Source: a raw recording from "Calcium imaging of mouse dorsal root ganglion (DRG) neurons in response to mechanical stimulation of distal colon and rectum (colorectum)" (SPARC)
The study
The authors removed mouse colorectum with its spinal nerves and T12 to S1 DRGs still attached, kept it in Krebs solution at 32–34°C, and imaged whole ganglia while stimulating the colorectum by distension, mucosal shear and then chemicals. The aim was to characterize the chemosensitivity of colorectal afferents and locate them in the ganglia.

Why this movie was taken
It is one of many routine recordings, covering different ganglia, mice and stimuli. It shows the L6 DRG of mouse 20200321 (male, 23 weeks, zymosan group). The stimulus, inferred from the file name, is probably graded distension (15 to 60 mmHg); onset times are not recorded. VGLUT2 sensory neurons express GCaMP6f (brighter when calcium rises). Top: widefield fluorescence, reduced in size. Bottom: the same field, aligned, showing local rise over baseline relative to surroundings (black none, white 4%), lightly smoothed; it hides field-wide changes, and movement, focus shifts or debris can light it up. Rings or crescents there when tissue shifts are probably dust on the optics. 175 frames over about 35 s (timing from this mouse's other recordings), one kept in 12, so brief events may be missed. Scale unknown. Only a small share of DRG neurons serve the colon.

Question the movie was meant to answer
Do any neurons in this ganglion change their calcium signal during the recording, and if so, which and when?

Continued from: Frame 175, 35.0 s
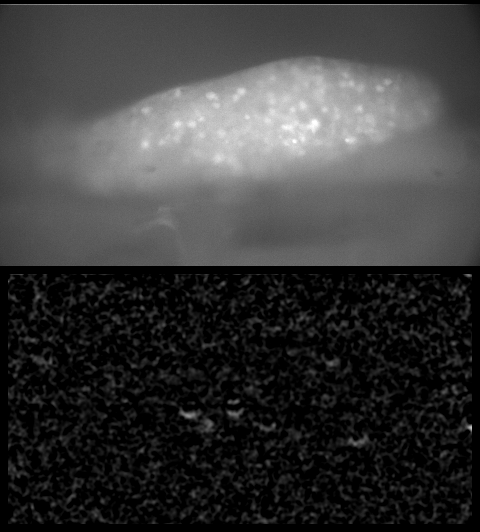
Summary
Colonic sensory neurons convert stretch of the gut wall into spikes. When spikes reach the soma in the DRG, calcium enters and GCaMP6f brightens; pumps and buffers then clear it. Here most L6 VGLUT2-lineage somata stayed quiet, while about four fired. After about 5 s of rest the ganglion was displaced four times for about 5 s each (5.4–10.5, 12.1–17.1, 18.5–23.5 and 25.1–30.2 s), probably by four distension steps. One neuron near the upper margin held a plateau of about 5% through the first displacement, fell on its release, fired again in the second, stopped about 3 s into it and stayed silent in the last two. A close neighbour rose weakly in the first displacement and clearly, by about 2–3%, in each of the next three. A far-end soma joined in the third and fourth. The neighbour faded within 1–2 s of each of the last three releases; the far-end soma did so after the fourth, having begun to fall just before the third. A deeper cell burst briefly near 6.6 and 8.4 s and flickered near 18.3 s. No new responder appeared after 31 s.

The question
Partly answered. About four neurons changed their calcium. The first upper-margin neuron (5.6–15.7 s; still visible as a compact spot at 12.3 s) and its neighbour (clear at 13.9, 19.9, 23.3 and 26.4 s) are best supported; the neighbour's signal survived two movement jumps and then decayed in place, and it is one cell firing repeatedly, not several. The far-end soma (about 18.9–23.3 and 25.3–31.2 s) comes next, then the deeper cell. The broad source (6.2–12 s), which faded alongside the first neuron, is plausible; the lower-margin soma (from about 20.5 s) remains doubtful, and the small spot beside it is movement. The rises are a few percent and hard to see by eye in the raw fluorescence. Without onset times the link to distension is inferred, but two other distension recordings of this ganglion show the same four-step displacement timing.

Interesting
1. The displacement may itself report the stimulus. Its four periods of about 5 s match the 15, 30, 45 and 60 mmHg steps of 5 s described for this preparation (PMC6513768). High confidence that the displacements are stimulus-linked, moderate that pressure rose at each step, because the last three displacements are similar in size. Test: synchronize pressure with imaging, and repeat with the nerve silenced by tetrodotoxin or lidocaine; signals that remain would be movement.

2. The neighbour behaves like a low-threshold afferent, a class defined by responding at all four pressures (PMC6513768), and it also responded at all four displacements in another recording of this ganglion (Lyr1_1d). The first neuron does not behave like a fixed-threshold cell: here it responded early and dropped out, whereas in that recording it fired mainly in the last two displacements. Desensitization, changing gut tone or ongoing activity could explain this. The deeper cell also fired between displacements there, which suits spontaneous activity. Moderate confidence for the neighbour, low for causes. Test: identical and randomized steps with long rests, unstimulated controls and retrograde labelling from the colon.

3. The lower-margin signal crept up over about 3 s at constant displacement and lasted about 13 s, whereas other cells decayed in about 1 s. It may fire persistently, perhaps after zymosan sensitization, or clear calcium slowly. Low confidence, because it brightens with displacement in other recordings and bright cells beside it move. Test: optical sectioning, nerve stimulation to measure decay, and saline-treated mice.

